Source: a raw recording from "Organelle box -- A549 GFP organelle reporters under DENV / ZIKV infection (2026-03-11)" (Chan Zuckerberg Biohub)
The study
Live A549 human lung adenocarcinoma cells, each well carrying one GFP-tagged organelle marker, were imaged in 3D every 6 h on a spinning-disk confocal, in two uninfected wells, one Dengue-infected and one Zika-infected well per marker. The collection allows organelles to be compared with and without infection.

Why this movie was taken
It is one uninfected control field, from well B3; the other control well is A3. Left, grey: GFP-tagged PNPLA2, a marker for lipid droplets, as a maximum projection that may not span the whole cell depth, shown with gamma 0.7 and fixed contrast; the brightest parts can saturate. Right, grey: label-free phase of the same field, one plane, reconstructed from brightfield. No virus was added here, and no channel reports infection. Only 4 frames, at 0, 6, 12 and 18 h after the first; in the infected wells filming began a few hours after virus addition. Scale 0.353 µm per pixel. Cells can move, divide or detach unseen between frames. Bleaching, drift and focus are not corrected. The field was not chosen for what it shows and may be uneventful.

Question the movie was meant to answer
Without infection, do the PNPLA2 signal, its distribution in the cells, and the cells' number and shape change over 18 h, and if so how?

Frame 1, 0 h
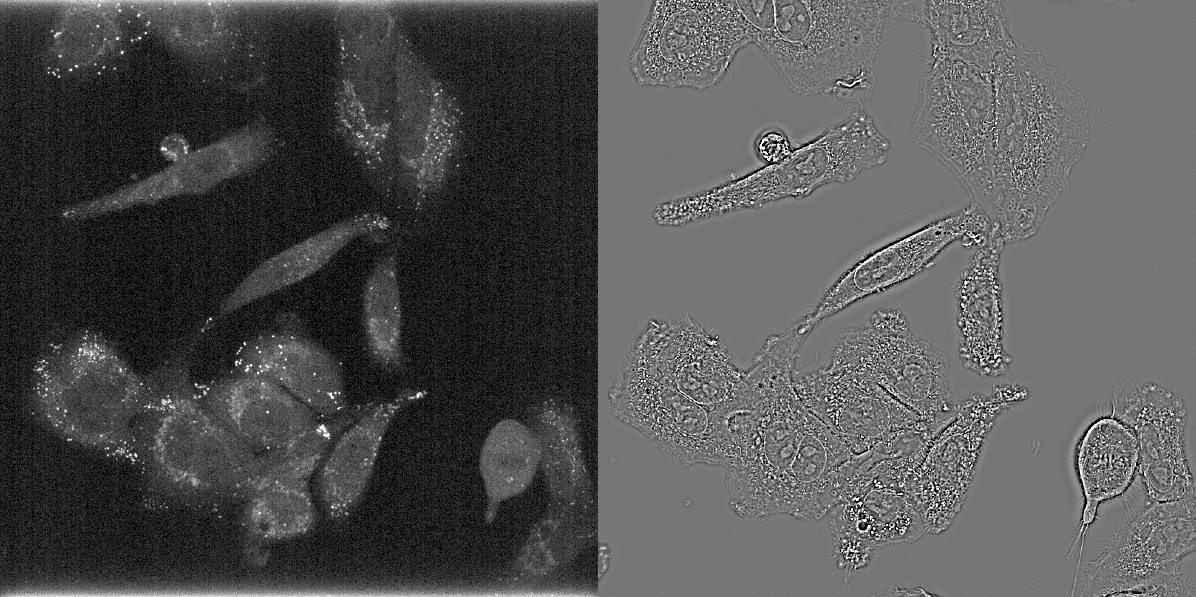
These A549 cells carry GFP on PNPLA2 (also called ATGL), the lipase that starts triglyceride breakdown on lipid droplets. In other work the enzyme moves between the ER, the cytosol and droplet surfaces, where its cofactor ABHD5 activates it and the fatty acids it frees feed mitochondria and membrane synthesis. Dengue is reported to consume droplets through lipophagy, so this virus-free field shows how much the marker and the cells change on their own. GFP reports where the enzyme is, not its activity or the amount of fat.

At the start, PNPLA2 occupies two pools: a diffuse, probably cytosolic and ER, haze and bright puncta, presumably droplets. The cells differ widely. Broad, spread cells hold many puncta around the nucleus or toward the margin, while several spindle-shaped cells have few, some gathered at their tips.

The culture is sparse, with one multicellular island, smaller groups and open substrate. One rounded cell beside a neighbour is probably in metaphase: it keeps thin retraction fibres, shows no nuclear outline, and has a central band in phase where GFP is slightly dimmer, as if chromosomes exclude it. A small, granular sphere on an elongated cell may be a dying cell or fragment. Most other cells are flat and attached, with intact nuclei.

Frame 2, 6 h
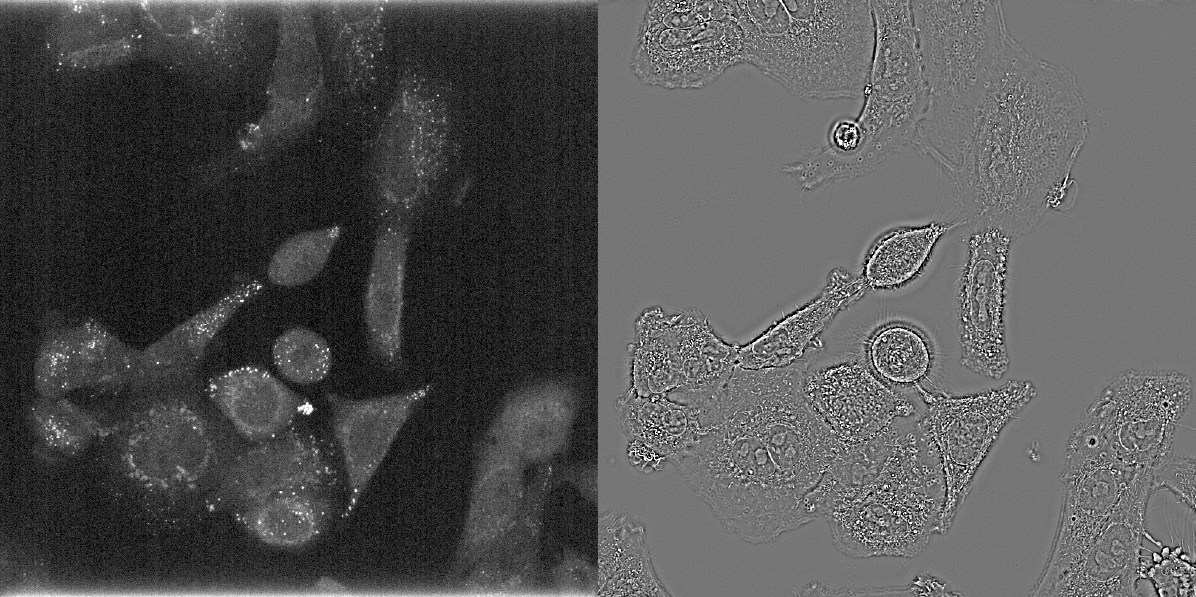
The uninfected culture keeps remodelling: cells migrate, change shape and probably cycle, while PNPLA2 still shows its diffuse and punctate pools. The earlier mitotic candidate is gone, and flat cells with intact nuclei and few puncta occupy its area. That fits completed division, but the daughters cannot be traced across 6 h.

Beside the island, another cell has rounded, with radial retraction fibres in phase, and is probably in mitosis. Its puncta lie around a clearer centre, as if the spindle and chromosomes push droplets outward, so rounding here has not dispersed the punctate pool. A spindle-shaped cell has shortened into a teardrop, keeping puncta at one tip; it may be retracting or entering mitosis. Near the flat cells, a partly visible cell has drawn in, leaving retraction fibres and carrying large rounded protrusions, probably blebs. Blebs form during spreading, cytokinesis and apoptosis alike (PMC6391022), so its fate is open.

The sphere-bearing cell has probably crawled to the upper group, carrying its granular passenger. Within the island, puncta line a cell margin and fill an extending process. The bright clump already present at that margin at 0 h is probably the one that now lies about 9 µm away, larger and brighter; it may be clustered droplets or a lysosomal aggregate. Puncta are therefore rearranged without virus, partly because the cells themselves move.

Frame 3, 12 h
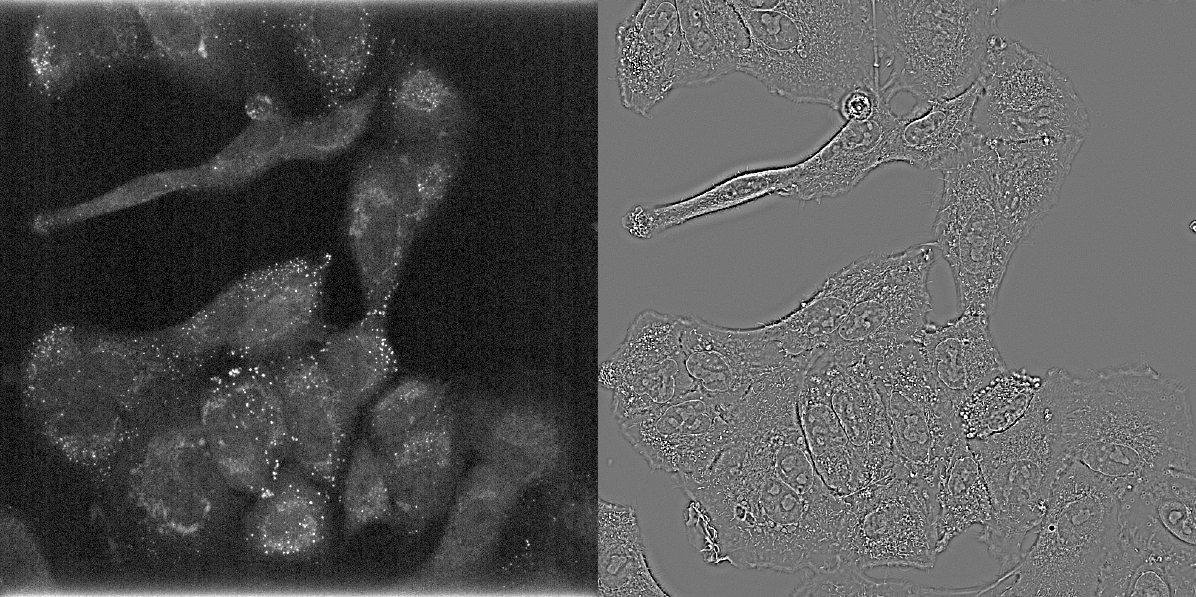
The uninfected culture is closing its gaps: cells spread, migrate and probably divide, so cells cover about 66% of the field (53% at 6 h) and the island now touches both the upper column and the group that held the first mitotic candidate. The beaded, elongated cell below the column has probably flattened to help make this bridge. More nuclei crowd the island. Close pairs alone do not prove division: one broad cell has shown two abutting nuclei inside a single PNPLA2-marked perinuclear ring since 0 h and is probably binucleate. The rounded cell is gone and flat, nucleated cells occupy its area, consistent with mitotic exit, but neither its daughters nor the teardrop cell can be traced.

PNPLA2 keeps both pools, with no field-wide loss or gain. Puncta are prominent in many island cells, along free edges and cell borders, while neighbours stay mainly diffuse. The very bright clump is no longer there; smaller ones lie nearby, perhaps because it dispersed or moved. In the upper group, the sphere-bearing cell is joined to an elongated, puncta-poor cell with its own nucleus, which reaches into open substrate. Division or arrival could explain this extra cell. The granular sphere still carries GFP, so it is probably a cell or cell fragment. One compact cell at the island edge is studded with beads, probably blebs, and may be retracting or re-spreading.

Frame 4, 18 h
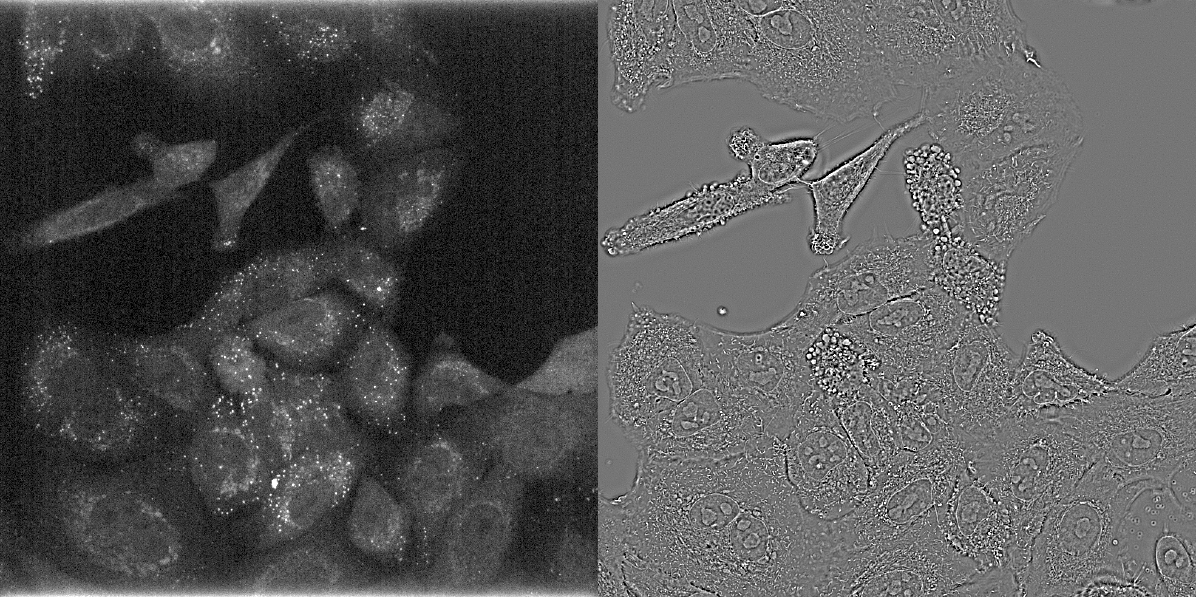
The uninfected culture keeps filling in, with cells now covering about 74% of the field. Cells close the gap between the island and the column above it, and the island spreads into the open area below. Elsewhere contact is lost: the chain of elongated cells pulls back from the upper group, its members shorten, and one becomes triangular, still tethered to the column by a thin process. A granular lobe on a compact member is probably the former sphere, now without its bright rim and with about half its earlier GFP.

Three compact cells, two in the column and one in the island, are densely covered in coarse granules in phase. The granules bulge past the cell outlines and few coincide with PNPLA2 puncta, so they are probably surface blebs rather than a sudden gain of droplets. The two column cells are joined by a bleb-covered neck where a flat, single-nucleus cell lay at 12 h, so they may be sisters re-spreading after division; stress or early death remains possible. The compact beaded cell of 12 h is no longer recognisable and flat cells occupy its place, which suggests that blebbing can be transient.

PNPLA2 keeps both pools, without a clear field-wide trend. Puncta that lined the island's edge near the column have given way to scattered ones, and a bright clump again sits among the island cells, close to one of the smaller clumps of 12 h. Without virus, then, crowding and cell shape change more consistently than the marker, whose cell-to-cell variation sets the baseline for infected wells.

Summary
PNPLA2 starts triglyceride breakdown on lipid droplets. In other work it moves between cytosol, ER and droplet surfaces, so GFP reports where the enzyme is, not its activity. In this uninfected field PNPLA2 kept a diffuse pool and a punctate, presumably droplet-associated pool from 0 to 18 h, in proportions that differed widely between neighbours. At 0 h the culture was sparse, with one island, smaller groups and a probable metaphase cell. By 6 h flat cells occupied that cell's area, another probable mitotic cell had rounded beside the island, with puncta around a clearer centre, and a cell at the field edge had probably blebbed. By 12 h cells had spread, migrated and probably divided, joining the island to its neighbours, while puncta marked some borders and free edges. By 18 h the island was denser and broader, but the elongated cells near the upper group had shortened, and three compact cells were coarsely granular, probably blebbing; two of them, joined by a neck, may be sisters. Divisions are inferred, because no daughters could be traced across 6 h.

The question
Partly. Cell number in the field rises: by eye, roughly 21, 25, 32 and 34 nuclei, and cells cover about 48, 53, 66 and 74% of the field at 0, 6, 12 and 18 h. Division probably contributes, but immigration cannot be excluded. Two other uninfected fields, one from each well, fill in similarly (about 45% to 73-77%). Cell shape changes in every interval: rounding at 0 and 6 h, spreading by 12 h, shortening at 18 h, and beaded or blebbing cells in several frames. PNPLA2 distribution changes within cells and between neighbours; one bright clump, present at 0 h, is larger at 6 h, smaller clumps remain at 12 h and a bright one is back at 18 h. The typical cell signal dips by about 15% at 6 h and then returns to its starting level, and puncta per cell area fluctuate without a steady trend. In the two other fields both measures are somewhat lower at 18 h than at 0 h. Uncorrected bleaching, focus and cell spreading, with a partial-depth projection, prevent reading such small drifts as biology.

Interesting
First, the rounded cell at 0 h has few puncta, and the cells in its area at 6 h are also puncta-poor and diffuse, as are many cells there later. Droplet state might be inherited, or reporter expression might differ between clones. Confidence is low; imaging every 10 minutes with a neutral-lipid dye and lineage tracking would test it.

Second, at 6 h the other rounded cell keeps puncta around a clearer centre. Droplets with bound PNPLA2 may persist through mitosis and be shared between daughters. Confidence is moderate for the arrangement, low for its meaning; live imaging with a DNA dye and a droplet dye would show partitioning.

Third, most coarse granules in three compact cells at 18 h lack matching PNPLA2 puncta and bulge beyond the cell outline. Similar beaded cells appear earlier, and flat cells later occupy their places, so transient blebbing during re-spreading is plausible; vacuoles, droplets without PNPLA2 or early death are possible. Confidence is moderate that they are not PNPLA2-coated droplets, low about the cause; annexin V, a caspase reporter, a membrane dye and a lipid dye would separate these.

